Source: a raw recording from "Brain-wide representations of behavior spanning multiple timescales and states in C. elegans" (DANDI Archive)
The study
The authors image neurons across the head of freely crawling adult C. elegans while measuring locomotion and feeding with a separate camera. They ask how neurons represent behaviour, over which timescales, and how this depends on the animal's state.

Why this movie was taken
It is one of 38 worms, some of which received one heat pulse halfway through about 16 min. It was not chosen for what it shows and may be uneventful. The young adult (NeuroPAL strain SWF702) carries nuclear GCaMP (brighter when calcium rises) and calcium-insensitive red proteins. Left: GCaMP as recorded, turning with the head. Top right: GCaMP centred and rotated. Bottom right: red markers, aligned alike; changes shared with it are motion or focus. Spots are neuronal nuclei, not identified. There are 100 volumes, 0.6 s apart, from 0 to 59.55 s. An infrared laser warms the worm by about 10 C for 1 s at about 16 s, gone within 3 s. Pixels are 0.36 µm; no scale bar. Frames are maximum projections over depth, lightly smoothed, so overlapping nuclei merge; fast movement smears them. Contrast is fixed within each channel. Bleaching is uncorrected, and the view may be rotated or mirrored.

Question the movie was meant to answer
Does GCaMP signal in head nuclei change during this minute, including around the heat pulse, and if so in which spots and when, beyond changes shared with the red channel?

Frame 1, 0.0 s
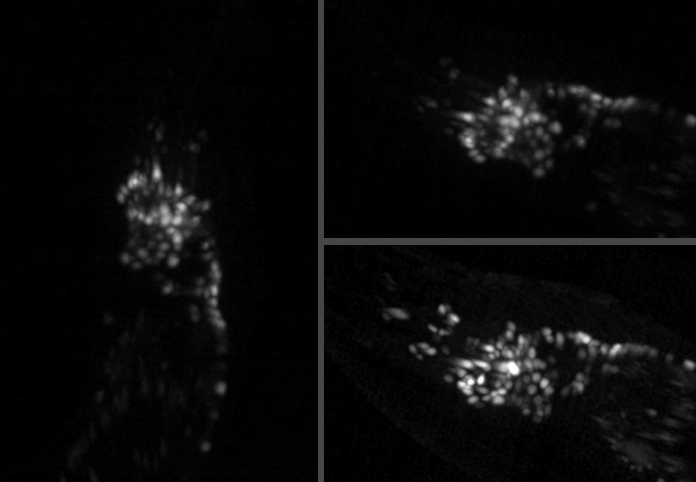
The head nervous system of an adult *C. elegans* is at its pre-stimulus baseline, about 16 s before the heat pulse. Most of its neuronal cell bodies pack into ganglia around the nerve ring, where sensory neurons, interneurons and head motor neurons connect. The dense cluster of nuclei is these ganglia. The row trailing back along one edge is probably the retrovesicular ganglion and ventral nerve cord, which would make that side ventral. The hazy specks behind are probably gut autofluorescence.

When a neuron depolarises, calcium enters through voltage-gated channels and reaches the nucleus, so nuclear GCaMP gives a slowed, smoothed readout of activity. In other work, AFD and other thermosensory neurons detect warming, and noxious heat drives reversal through command interneurons such as AVA. The pulse tests how such a brief input spreads through a network already encoding the worm's movement.

GCaMP is graded across nuclei now, brightest mid-cluster and weaker in the rear ganglia. Its pattern differs from the red markers: several foremost nuclei are clear in red yet faint in GCaMP. That could mean low calcium or simply little sensor, so one frame cannot say who is active; only changes over time can. Several front nuclei are drawn out lengthwise, so the head is already moving within the scan, as expected of a worm that the behaviour record has crawling forward.

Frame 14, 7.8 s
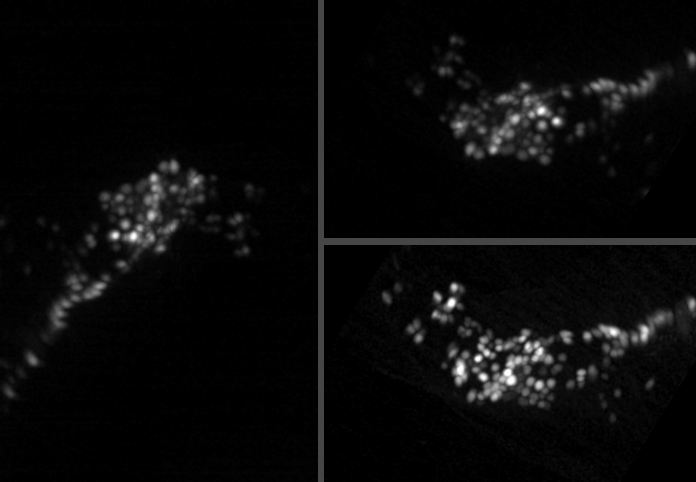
The worm is bending its head rhythmically, as in crawling; the behaviour record has it moving forward throughout. Its neck curves alternately toward and away from the presumed ventral cord: toward it near 2.4 s, away by 5.4 s, and toward it again at 7.8 s, when the foremost nuclei also curl that way. This fits a cycle of roughly 5 s. In other work, head motor neurons such as RMD and SMD drive these bends by contracting opposing muscles.

Most GCaMP differences here are probably bending and overlap, since both channels rearrange together. The best candidate for a calcium rise is a small group at the rear, cord-side edge of the main cluster: it starts to brighten at 7.2 s and is clearly brighter at 7.8 s, and one of its two main nuclei stays faint in red. It could be activity tied to the bend, but so brief a rise cannot yet exclude changed overlap. Because the heat pulse has not come, any rise would be spontaneous or linked to movement.

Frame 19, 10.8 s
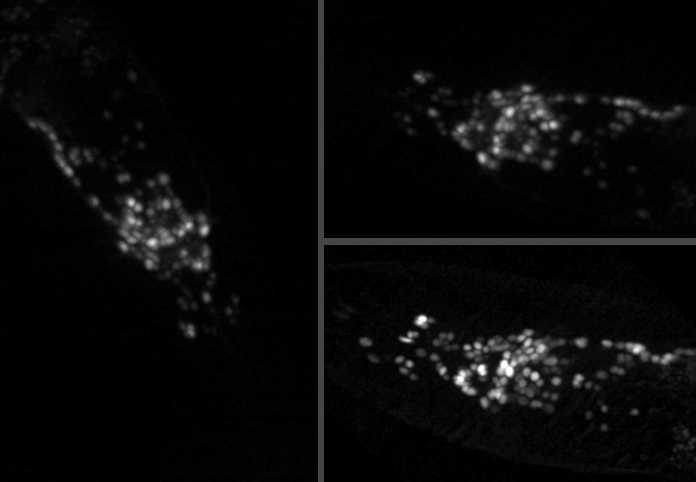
The worm is making a sustained turn toward its presumed ventral side: the head's axis swings through roughly a right angle in 3 s, and the neck and foremost nuclei stay curved toward the cord until about 10.2 s before largely straightening by 10.8 s. This prolonged bend weakens my estimate of a regular 5 s cycle.

A pair of neurons at the rear, cord-side edge of the main cluster now looks like the strongest case for real calcium activity. Their GCaMP signal stands out from 7.8 to 9.6 s through large changes in orientation, then is weaker at 10.8 s when the nuclei are sharp again; the red markers there show no matching rise and fall. The 10.2 s smear hides exactly when the decline began.

The timing suggests a link to the bend. In other work, SMDV and RIV neurons are active with ventral bending, but this pair cannot be identified, and overlap may still contribute. Heat is not involved, since the pulse is about 5 s away.

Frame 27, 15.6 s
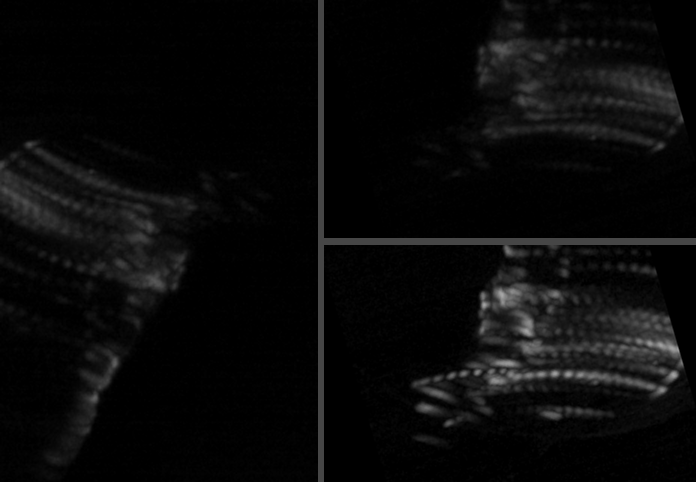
The worm ends a forward crawl and then breaks into a sudden, fast movement. From 10.8 to 13.8 s its head makes only a brief curl toward the presumed ventral side, near 12.6 s, then straightens. The behaviour record puts the start of backward crawling at 13.8 s, about 2 s before the expected pulse, so this reversal probably began without heat. At 15.0 s sharp nuclei sit among streaked ones, so the lurch began partway through that depth scan. By 15.6 s every nucleus is drawn into a long trail of repeats in both channels, showing displacement of tens of micrometres within one volume.

The lurch resembles an escape: in other work, heating the head makes worms reverse, turn sharply and crawl off (PMC3703451). It starts slightly before the nominal pulse, so either the pulse time is about a second off or the lurch too was spontaneous.

One neuron already stands out before it. From 12.6 s a nucleus on the cord side of the brightest red pair has the strongest GCaMP in the cluster, with only moderate red, and it is still sharp and brightest at 15.0 s. A second nucleus, on the far side of the cluster from the cord, brightens by 13.2 s. Both precede the expected pulse. The faint GCaMP at 15.6 s is motion blur, not falling calcium. The candidate pair does not clearly flare at the 12.6 s curl, weakening its link to ventral bending.

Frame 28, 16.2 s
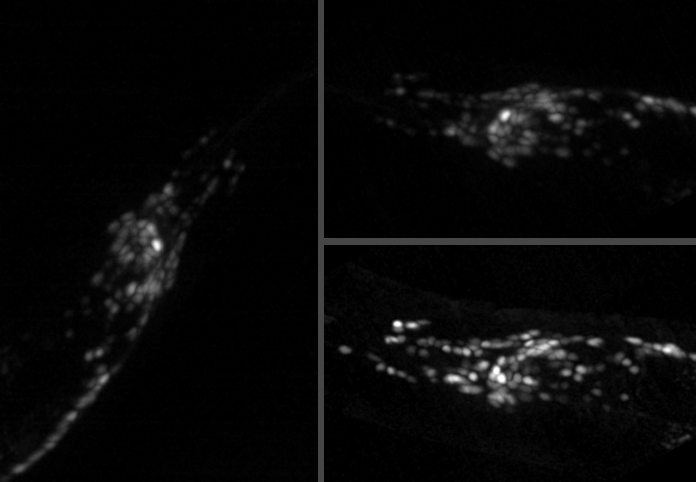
The worm is backing up with the stage keeping pace: the ganglia are compact again within one volume, the head and neck lie extended with only a gentle curve, and the head's axis points some 80 degrees away from its direction at 15.0 s. The behaviour record shows the reversal continuing, so sharp nuclei do not mean that the worm has paused.

One neuron at the front of the main cluster now has by far the brightest GCaMP. It aligns with only a moderate red nucleus, on the cord side of the brightest red pair, so motion or focus is an unlikely explanation. It sits where the brightest neuron sat just before the lurch and is now about a fifth brighter. Its rise was therefore already under way; heat or the stronger movement may have added to it but did not start it.

Most other nuclei are sharp again, yet their GCaMP is roughly a tenth weaker relative to red than before the lurch, and the far-side nucleus that was bright at 14.4 s no longer stands out. Two other heated worms show a similar broad dip at their lurch. GCaMP itself probably fluoresces less when warm, and many neurons may also have quietened as the worm reversed. No ganglion-wide surge is visible, though the pulse may still be on and nuclear calcium lags behind firing.

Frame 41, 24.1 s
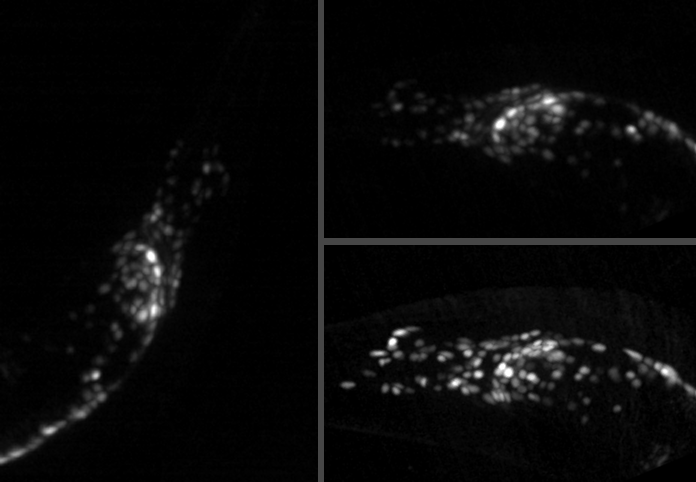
A long reversal is engaging a growing set of neurons. The behaviour record has the worm crawling backward throughout, and the warming has probably ended by now (gone by about 19 s), so a sustained network or behavioural state is more likely than a direct thermal effect. The first bright neuron stays near its peak until about 23 s, then weakens by 24.1 s. The neuron just anterior to it climbs steadily from 16.8 s, roughly doubling, overtakes it by 22.9 s and is clearly brighter at 23.5 to 24.1 s. The red markers show no matching change, so activity is passing from one cell to the other.

The neck meanwhile bends toward the presumed ventral side (18.6 to 21.7 s), straightens, then bends the other way, so these neurons do not simply follow the bends. A third neuron, at the main cluster's rear, cord-side edge, also climbs smoothly, from a low level at 17.4 s to more than double by 24.1 s, through both bends; overlap alone is therefore a poor explanation. In other work, AVA calcium rises with backward movement and peaks around its end (PMC8439659). The anterior and rear neurons behave like members of such a group, but neither can be identified here.

Farther back, near the presumed retrovesicular ganglion, one nucleus of a close pair brightens from about 21 s without a red counterpart, apparently a later response.

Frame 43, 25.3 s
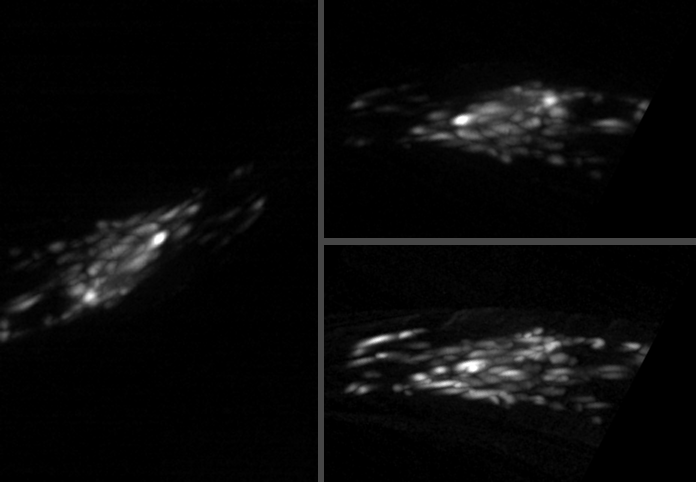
The worm, still in the same recorded reversal, unbends its neck quickly and slides backward along its own axis. At 24.1 s the presumed ventral cord lies on the outside of the neck bend. By 24.7 s the rear nuclei smear sideways as the neck swings, and by 25.3 s head and neck are nearly straight, with nuclei stretched lengthwise in both channels. Smear alone could not tell forward from backward travel; the locomotion record does.

Of the two active neurons at the front of the main cluster, the anterior one stays intensely bright throughout. Its posterior partner, the one that was bright first, goes on losing signal at 24.7 s before merging into haze at 25.3 s. Its decline began before the smear, so blur cannot explain it: the early neuron is switching off while the anterior one continues.

The neuron at the cluster's rear, cord-side edge stays bright as the neck straightens, continuing the climb that began near 17 s, with no comparably dominant red signal. This argues against bending-induced overlap as the cause of its brightness. The retrovesicular nucleus is still bright at 24.7 s but cannot be judged through the later smear.

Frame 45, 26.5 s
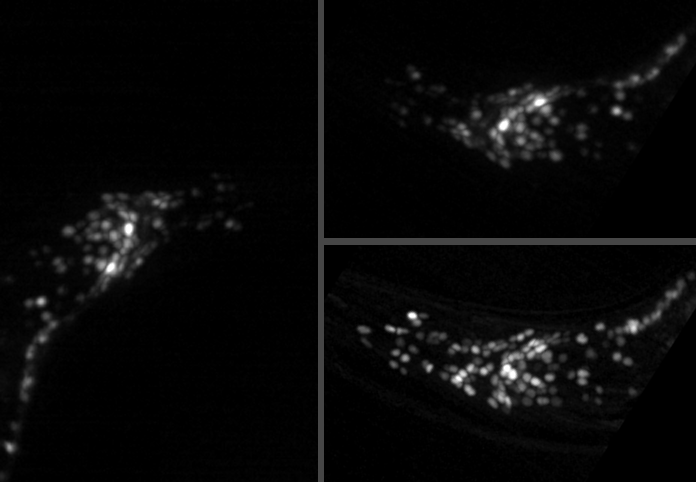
The worm is bending its neck quickly toward the presumed ventral side as it backs up: nearly straight at 25.3 s, it has the cord on the inside of a strong curve by 26.5 s. The behaviour record places this within the continuing reversal, so it is probably one phase of a backward crawling wave rather than the turn that ends an escape.

Sharp nuclei now settle two doubts. The anterior of the two active neurons stays intensely bright through the bend, while its posterior partner has fallen to about half its peak, so their activity has diverged. Near the presumed retrovesicular ganglion, one nucleus of the close pair outshines its neighbour in GCaMP although their red markers are similar, supporting a real calcium response lasting beyond 24.1 s.

The neuron at the main cluster's rear, cord-side edge holds the high level it has been climbing toward since about 17 s, again without an obvious red match. It was also bright during the opposite bend, so it is not simply a ventral-bend signal, and crowding explains little of a rise that lasts some 10 s.

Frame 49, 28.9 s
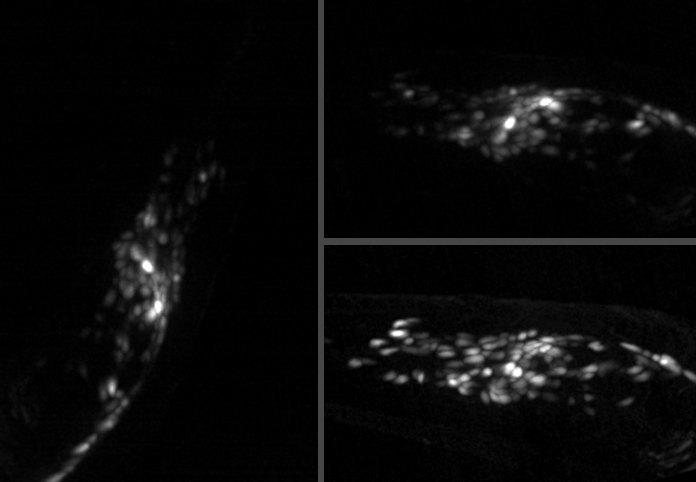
The worm is carrying its crawling wave on into the opposite phase. The presumed ventral cord lies inside the neck bend at 26.5 s, the neck is nearly straight by 28.3 s, and the cord is on the outside by 28.9 s. With the similar posture at 24.1 s, this makes a full cycle of about 5 s. The rear cord swings sideways first, smearing at 27.1 s, while the foremost nuclei still curl ventrally at 27.7 s and straighten later. A bend changing from rear to front suggests backward crawling, though head tracking and the short visible neck keep this tentative.

The bright neuron at the front of the main cluster and the nucleus at its rear, cord-side edge stay strong in GCaMP through both bend phases, without comparable changes in red. Their calcium therefore tracks something slower than individual bends, possibly a sustained reversal state. One nucleus of the pair near the presumed retrovesicular ganglion also stays brighter than its neighbour, although stretching at 28.9 s makes its level uncertain.

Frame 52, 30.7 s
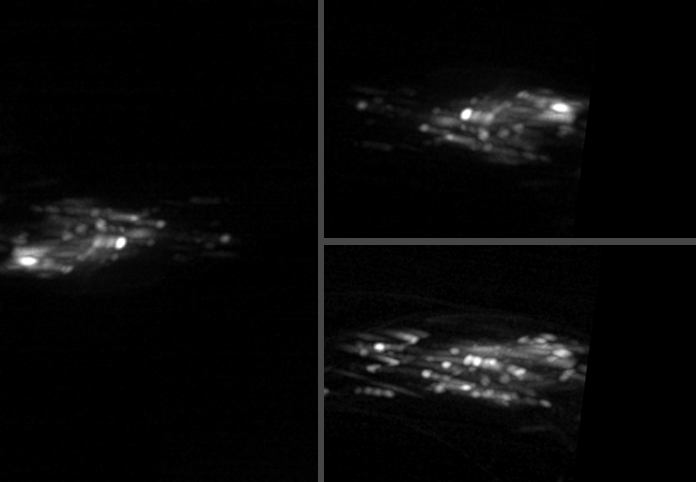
The worm is probably still reversing, and its head is being drawn into line with the body behind it. At 29.5 s the neck is bent with the presumed ventral cord on the outside, and the rear cord already points along the direction the head adopts about a second later. The head axis swings through some 50 to 60 degrees as the neck straightens. Head orientation following body orientation is what backward crawling predicts, strengthening my tentative reading, although simple unbending could look similar. By 30.7 s the worm is sliding fast along its axis, and the apparent spread of the ganglia comes from motion during the depth scan.

The neuron at the front of the main cluster and the one at its rear, cord-side edge keep high GCaMP throughout, without matching dominance in red, as expected of a sustained state. The nucleus near the presumed retrovesicular ganglion still outshines its neighbours at 29.5 and 30.1 s, so that response also persists until it leaves view.

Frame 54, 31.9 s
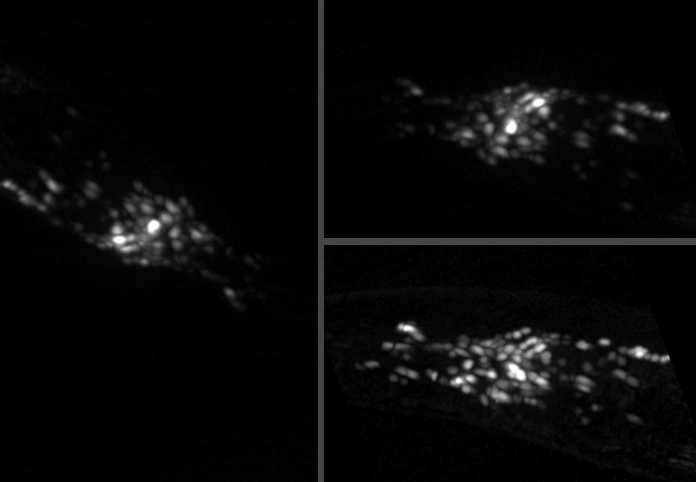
The worm is slowing at the end of its long reversal: its stretched ganglia are compact again by 31.3 s, the head axis swings by roughly 30 degrees while the neck straightens, and only mild lengthwise smearing remains at 31.9 s. The behaviour record shows backward speed dropping about now and the reversal ending at 31.9 s.

The anterior neuron, which took over from the first bright one, and its partner at the rear, cord-side edge both keep their calcium high across this change in speed. The anterior neuron keeps its place just in front of the bright red pair, so it is the same cell, although tissue shifts have carried the group slightly rearward. The first bright neuron remains dim beside them.

These two therefore do not follow moment-to-moment speed. They have been bright for much of one unusually long reversal, about 18 s, so a single sustained reversal command could explain them. The retrovesicular nucleus, by contrast, is clearly dimmer by 31.3 s than at 30.1 s, so that response may be fading before the reversal ends.

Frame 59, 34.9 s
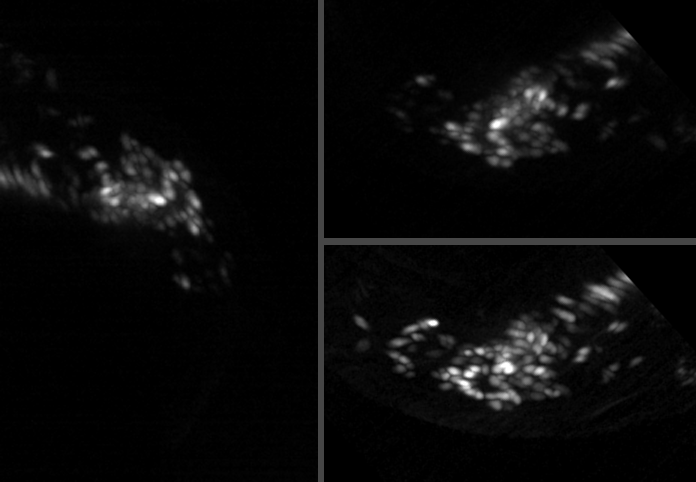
The worm has ended its long reversal and is curling into a deep bend toward its presumed ventral side. The behaviour record shows no sustained reversal between 31.9 and 34.9 s and almost no net travel, so this is probably the kind of turn that follows a reversal. The bend begins in front, as a turn or forward movement would: the foremost nuclei curl toward the cord by 33.7 s and the head is strongly bent at 34.3 s, while the rear cord is still nearly straight. That cord then swings and smears sideways at 34.9 s, leaving it along the inside of the curve.

The two main neurons now part. The anterior one stays very bright, dipping only slightly at 34.3 s. Its partner at the rear, cord-side edge falls from 33.1 s and is about a fifth lower by 34.9 s, with a partial rebound at 34.3 s, and red shows no comparable loss until the last, blurred volume. The rear neuron therefore seems to follow backward movement more closely, while the anterior one carries on through the pause. In other work AVA calcium decays slowly after a reversal (PMC8439659), which could suit the anterior neuron. Bending and crowding may contribute to the rear neuron's drop.

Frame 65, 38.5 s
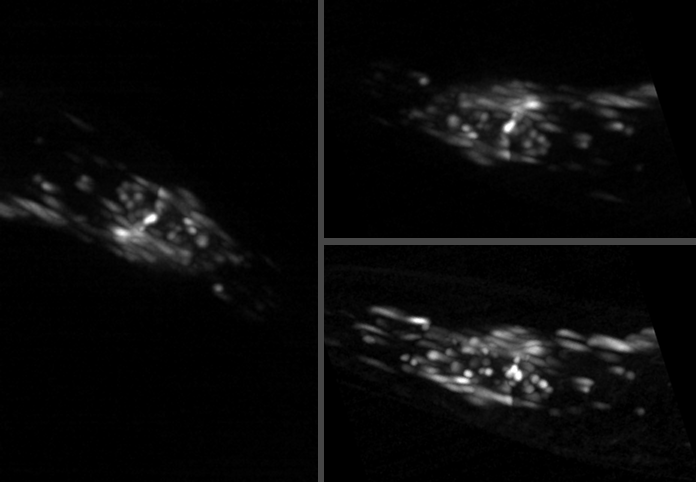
The worm is backing up again, more slowly: the behaviour record marks a second reversal from 34.9 to 38.5 s. It releases its deep ventral bend within one volume, so that the neck has largely straightened by 35.5 s and bends mildly the other way by 36.7 s. Nuclei stay fairly sharp until 37.9 s, in keeping with slow travel. At 38.5 s some nuclei remain round while others streak lengthwise in both channels, so the speed along the axis changed partway through the depth scan, just as the reversal ends. The heat is long gone, making this probably a self-generated change in locomotion.

The anterior neuron keeps the strongest GCaMP, almost unchanged, and its rear, cord-side partner recovers part of its loss by 37.3 s, neither with a matching red change. A rear signal that falls between the reversals and partly returns in this one suggests a neuron tied to backward movement. The anterior neuron, bright through reversal, pause and reversal, fits a longer-lived state.

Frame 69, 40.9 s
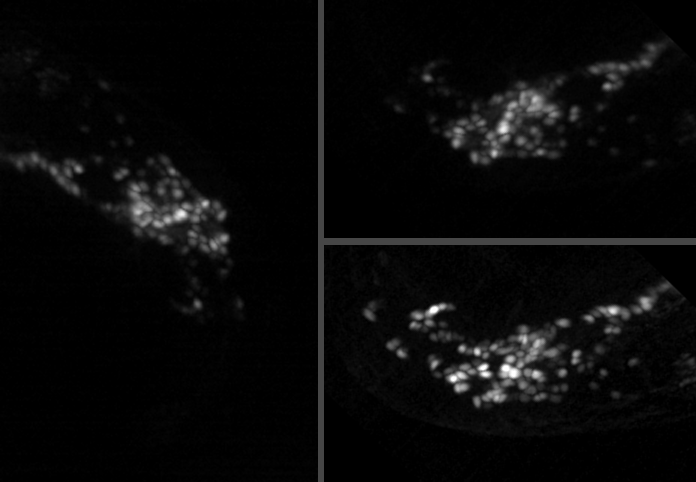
The worm switches to forward crawling and bends toward its presumed ventral side; the behaviour record shows forward travel between the reversals that end at 38.5 s and begin at 41.5 s. Its nuclei are compact again by 39.1 s, with the ventral cord still on the outside of a mild neck curve through 39.7 s. The rear cord then sweeps across, smearing sideways at 40.3 s, and by 40.9 s lies on the inside as the foremost nuclei curl the same way. Front and rear change almost together, so the bend's direction of spread cannot be read from the head alone.

Both main neurons lose signal as the worm goes forward. The rear, cord-side one drops by about a third from 39.1 to 40.9 s and fades into its neighbours. The anterior one falls by over a tenth, its clearest dip so far, while the neighbouring red pair stays strong. Similar weakening of the rear neuron accompanied the pause near 34 s. Both stayed bright in the ventral bend at 26.5 s, during reversal, so direction of travel explains their dimming better than posture does, although crowding remains a lesser alternative.

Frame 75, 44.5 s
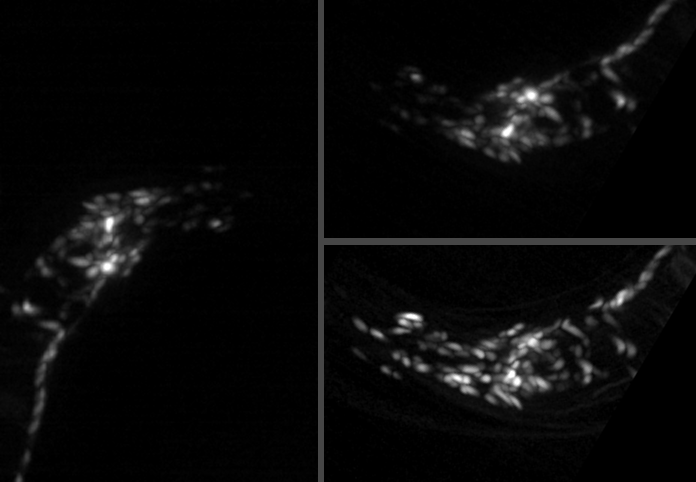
The worm starts a third recorded reversal at 41.5 s, and its reversal-linked neurons switch back on with it. Its neck unbends from one ventral bend by 42.1 s and stays nearly straight with compact nuclei through 43.3 s. At 43.9 s the rear ganglia turn toward the presumed ventral side while the foremost nuclei still lag; by 44.5 s the rear cord points steeply away from the head's axis. A bend entering from the rear is what backward crawling predicts, with the body pulling the head round, and the record shows fast backward travel.

The neuron at the cluster's rear, cord-side edge brightens from 42.1 s and is intense by 43.9 to 44.5 s; the anterior neuron regains its full brightness at 42.7 s. Neither has a matching red change, and both follow the reversal's start by about a second, a lag expected of nuclear calcium. Both are bright inside this deep ventral bend but dimmed in the shallower one at 40.9 s, during forward travel, so bending itself does not set their level. Squeezed, overlapping nuclei could still inflate the rear spot at 44.5 s. Farther back, the nucleus near the presumed retrovesicular ganglion also brightens from 42 s, so its earlier response probably recurs.

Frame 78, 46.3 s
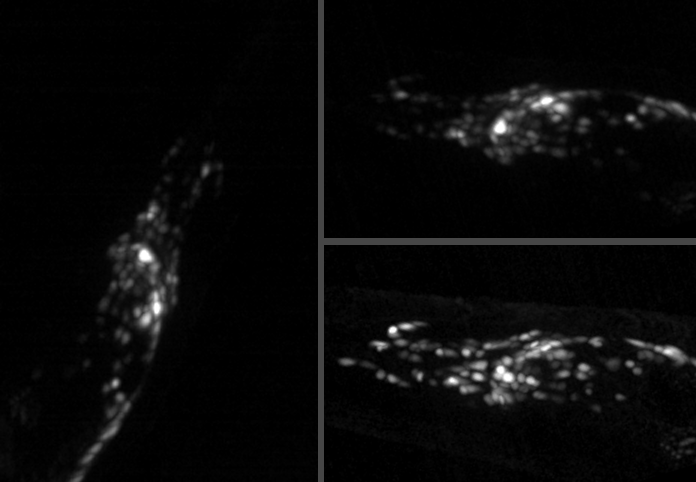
The worm springs out of its deep ventral bend within about 1 s and starts bending the other way. Its head swings into line with the rear cord by 45.1 to 45.7 s. By 46.3 s the rear cord leads into a new bend, lying on the outside, while the head stays nearly straight. The head falling into line behind the body and a second bend entering from the rear both strengthen the case for backward crawling, though tracking still hides the true direction.

The persistently bright neuron and the spot at the cluster's rear, cord-side edge keep high GCaMP as the neck opens out, without matching dominance in red. Squeezing is therefore a poorer explanation for the rear spot than I suggested, and sustained calcium during a probable reversal fits better. A nucleus beside it also brightens at 46.3 s, but one volume cannot exclude overlap.

Farther back, near the presumed retrovesicular ganglion, one nucleus of a close pair again outshines its neighbour despite similar red signal, so this response probably persisted or recurred.

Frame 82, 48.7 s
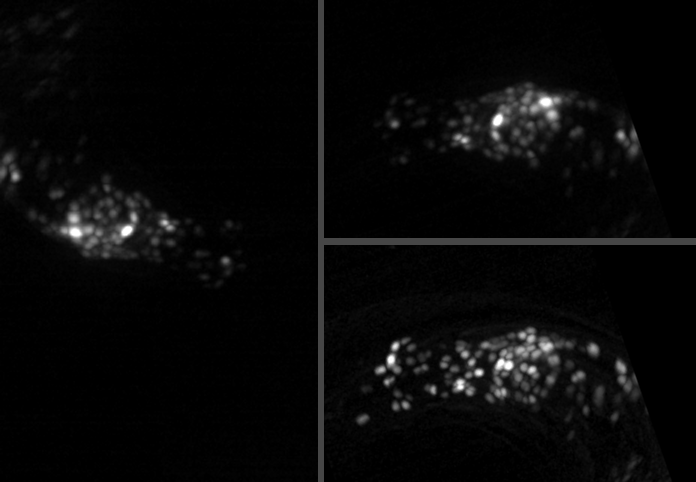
The worm is probably still backing up, along a curved path. The neck keeps its bend with the presumed ventral cord on the outside, and the head axis swings through roughly 80 degrees in 2.4 s. The rear leads: the cord behind the head has turned to its new direction by 47.5 s, the head adopts a similar one about a second later, and by 48.7 s the rear has curved further still. The head following the body's orientation again favours reversal, although stage tracking hides net travel.

The persistently bright neuron and the spot at the cluster's rear, cord-side edge stay intense throughout. By 48.1 to 48.7 s nuclei are sharp and the rear spot resolves as a compact nucleus with no comparably dominant red match, so overlap now explains it less well. The dimmer nucleus beside it also remains visible, so its brightness at 46.3 s was not a single-volume accident. Both main signals outlast a large turn, which fits a sustained state such as reversal rather than head orientation. The retrovesicular pair cannot be followed as the rear leaves view.

